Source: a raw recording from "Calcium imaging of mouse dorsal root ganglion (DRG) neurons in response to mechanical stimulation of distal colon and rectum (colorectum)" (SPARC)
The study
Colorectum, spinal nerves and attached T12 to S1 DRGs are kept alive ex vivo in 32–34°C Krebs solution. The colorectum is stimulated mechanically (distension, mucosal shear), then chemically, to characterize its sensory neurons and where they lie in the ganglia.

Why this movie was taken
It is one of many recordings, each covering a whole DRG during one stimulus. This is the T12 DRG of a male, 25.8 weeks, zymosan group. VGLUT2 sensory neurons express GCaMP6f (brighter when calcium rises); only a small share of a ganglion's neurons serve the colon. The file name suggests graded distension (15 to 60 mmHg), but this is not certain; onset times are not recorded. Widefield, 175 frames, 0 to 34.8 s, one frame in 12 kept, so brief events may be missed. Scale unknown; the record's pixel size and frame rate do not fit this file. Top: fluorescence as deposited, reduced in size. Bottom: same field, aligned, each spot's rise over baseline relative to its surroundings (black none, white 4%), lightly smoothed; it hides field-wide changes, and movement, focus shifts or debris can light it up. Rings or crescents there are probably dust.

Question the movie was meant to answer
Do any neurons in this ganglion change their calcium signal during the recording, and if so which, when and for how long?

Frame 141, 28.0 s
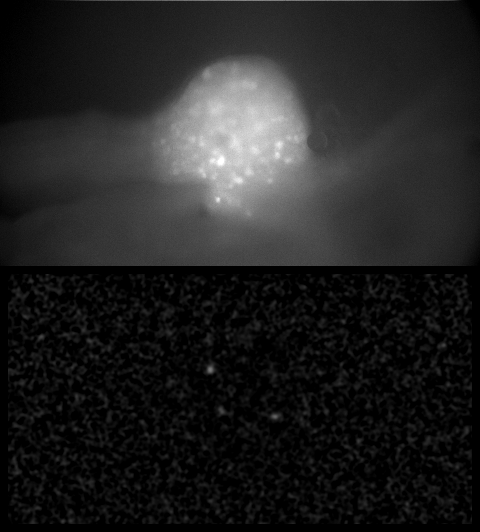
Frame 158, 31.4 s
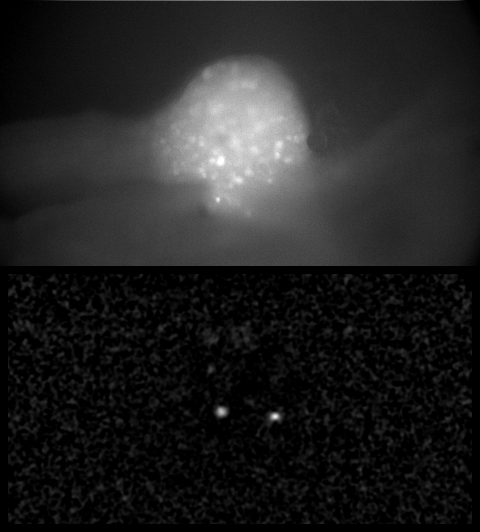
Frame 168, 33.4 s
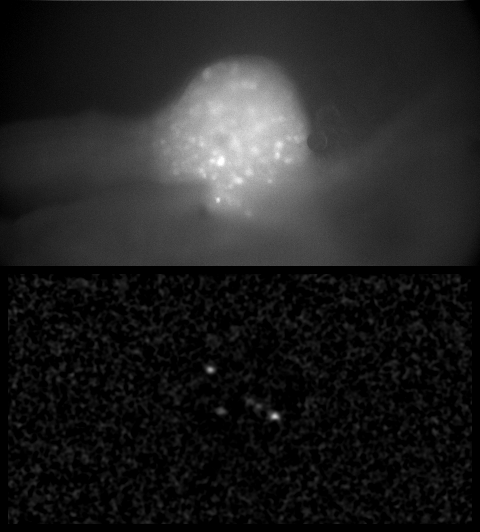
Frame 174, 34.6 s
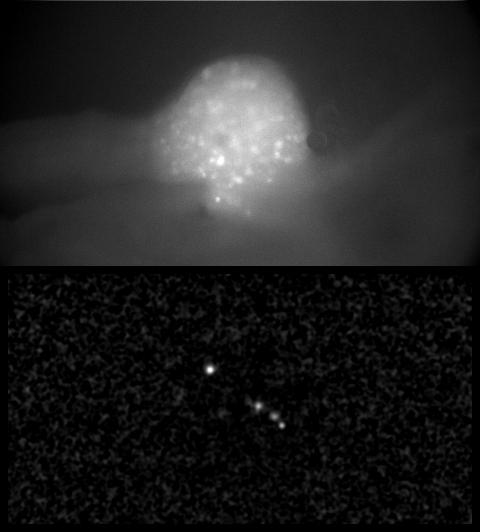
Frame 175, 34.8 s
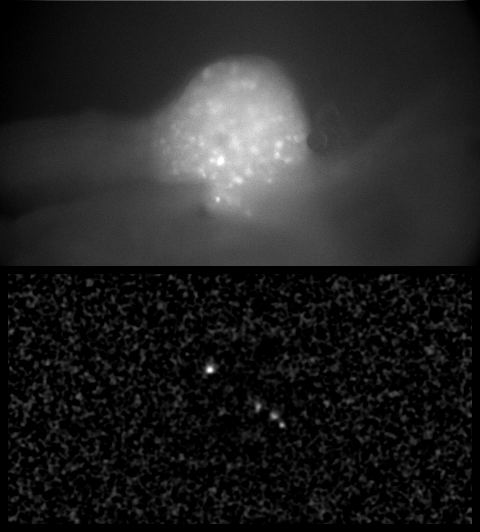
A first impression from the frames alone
Activity appears in a row of adjacent neurons beside a soma that was already firing. Seen: the second lateral soma is strongly loaded from about 30 s. Two weak foci appear on its inner side from about 32.2 s, and one becomes a compact soma by 33.8-34.2 s. A third lateral soma appears on its outer side at 33.8-34.0 s. At 34.6 s three compact signals form a nearly straight row of close neighbours while most of the ganglion stays quiet. Established: satellite glia and gap junctions can couple DRG somata, and coupling can rise after inflammation. Inference: calcium activity may recruit neighbours over 2-4 s. Shared distension input to clustered afferents, or chance, could give the same picture. The order in which both sides join after the strong cell is what earns a second look.

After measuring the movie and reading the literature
Row of active sensory neurons, no spread shown
Three nearby sensory neurons really are lit in a row at the end of this one recording, but the middle neuron was followed by its neighbours after only 1 of its 4 rises, so the movie does not show one neuron switching on the next.

What cannot be decided comes first. Recruitment of one neuron by another needs full-rate onset lags, a lag-aware neighbour test, the pressure record and a coupling blocker. None was available or run, and my neighbour test looked only at simultaneous changes.

What is seen: one event in one movie. Three compact neurons form a short row at the end. In the deposited-fluorescence panel the inner cell rises about 4.8% from 33.4 s and the outer about 3.4% from 34.0-34.2 s, while the middle cell dims, so they are not its scattered light. None of 65 other bright spots rises more than 1%, although places at the ganglion margin change by up to 1.6%. The image shifts at 33.0 and 34.6 s but is steady in between.

Could processing produce it? The cells appear in both panels, so the difference display did not create them. Widefield imaging projects depth, so cells that look adjacent may not touch. Smoothing and keeping one frame in 12 blur the order, and the background ring of the outer cell includes the middle cell.

Spread from the middle cell is not supported. Only 1 of its 4 rises was followed within 4 s by a neighbour in the row. A cell about 60 px away rose together with the inner one. The inner site was active without the middle cell in 2 of 4 other T12 movies and the outer in 1 of 4, partly at another focal setting. Near pairs showed no significant simultaneous excess in 5 of 5 T12 movies, p from 0.06 to 0.80.

Against my reading: a row among five random active sites has only an 8% chance, one movie leans toward near-pair co-activation, and another lateral cell rose 2.0 s before the middle cell at 13.4 s. Similar triplets of sites do occur in 3 of 4 other T12 movies.

Shared input may contribute. Displacement forms 5-s holds in 3 of 3 T12 distension movies, as in the published protocol, and the last ended at 33.0 s. That it reports pressure is inference. The excess of onsets after releases is weak (11 against 7.1, p=0.077, post hoc), the inner cell's first rise came earlier, and 1 of 12 sites was active again in the repeat.

The source paper, as far as read, does not discuss this. The nearest opened paper reports clustered firing after nerve injury. Nothing new is established here. The mechanism is untested, and the claim covers these three cells only.

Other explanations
Local recruitment (satellite glia, gap junctions, chemical cross-excitation), about 7%. For: joining order, proximity, 11.4 to 13.4 s pair, zymosan group. Against: followed after 1 of 4 rises; coincident distant cells; no significant zero-lag excess in 5 of 5 movies. Lagged test not run. Cause untested.

Shared distension or release input, about 30%. For: image displacement makes a staircase of about 5-s holds in 3 of 3 T12 distension movies; the last large hold here ends at 33.0 s, before the 33.4-34.0 s rises. That displacement reports pressure is inference. Against: inner1's first rise (32.2 s) precedes the release; inner1 and outer did not respond to the 26.4 s release; onsets within 2 s were 11 against 7.1 expected after releases (p=0.077, post hoc) and 8 against 7.1 after steps (p=0.43); only 1 of 12 sites was active again in Lyr2_3.

Motion or focus artefact, about 2%: 0 of 65 bright spots rose more than 1%, though margin spots changed up to 1.6%. Scattered light, about 1%: opposite signs.

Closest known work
Nearest opened: PMC12140901 (passages): clustered firing of adjacent neurons in nerve-injured mouse DRG in vivo, evoked by vessel poking with mean delay 10.8 s. Same: neighbouring somata active in calcium imaging. Differs: here ex vivo, no nerve injury, sequential, one event. Left as new: nothing established; only an untested single sequence in a colon-inflammation group.
- PMC8776619 (cluster firing 2022) and PMC5017920 (coupled activation, Kim 2016): tried, not in the open collection; known only through citations in checks.
- PMC4602093 (passages): review; colonic inflammation raises dye coupling of satellite glia in mouse DRG 6.6-fold. Differs: no neuronal recruitment shown.
- PMC9916822 (passages): 3-23% of neurons dye-coupled to glia around neighbours at 8-24 months, 0% at 3 months; this mouse is about 6.
- PMC4549732 (passages): describes cross-excitation as chemically mediated.
- PMC6513768 (passages): high-threshold colorectal afferents cluster caudally in L6, other classes spread out. Same kind of preparation; T12 not tested.
- PMC11017743 (passages): spontaneous activity in DRG of inflamed mice; background activity is ordinary.

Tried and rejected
- Scattered light, motion and focus as the cause: rejected for the compact spots.
- Zero-lag neighbour co-activation: no significant excess in 5 of 5 T12 movies; differences +0.007, -0.045, -0.050, +0.038, +0.111. Few pairs (4-11 per movie), uncorrected.
- Lagged neighbour test with a null: not run; only the hand count 1 of 4.
- Release-locked onsets: p=0.077, post hoc.
- Measurement bias found: the background ring around outer (8-14 px) includes strong at 11 px, so strong's brightening lowers outer. This can explain its -0.48% and can hide a small recruitment; strong's late fall would add a little to outer's rise.
- Dual-plane simultaneity from matching motion of Lyr1_2 and Lyr2_3 (r=0.84): not adopted, staircases are about 1 s apart.
- First trace script failed, repeated in a check.

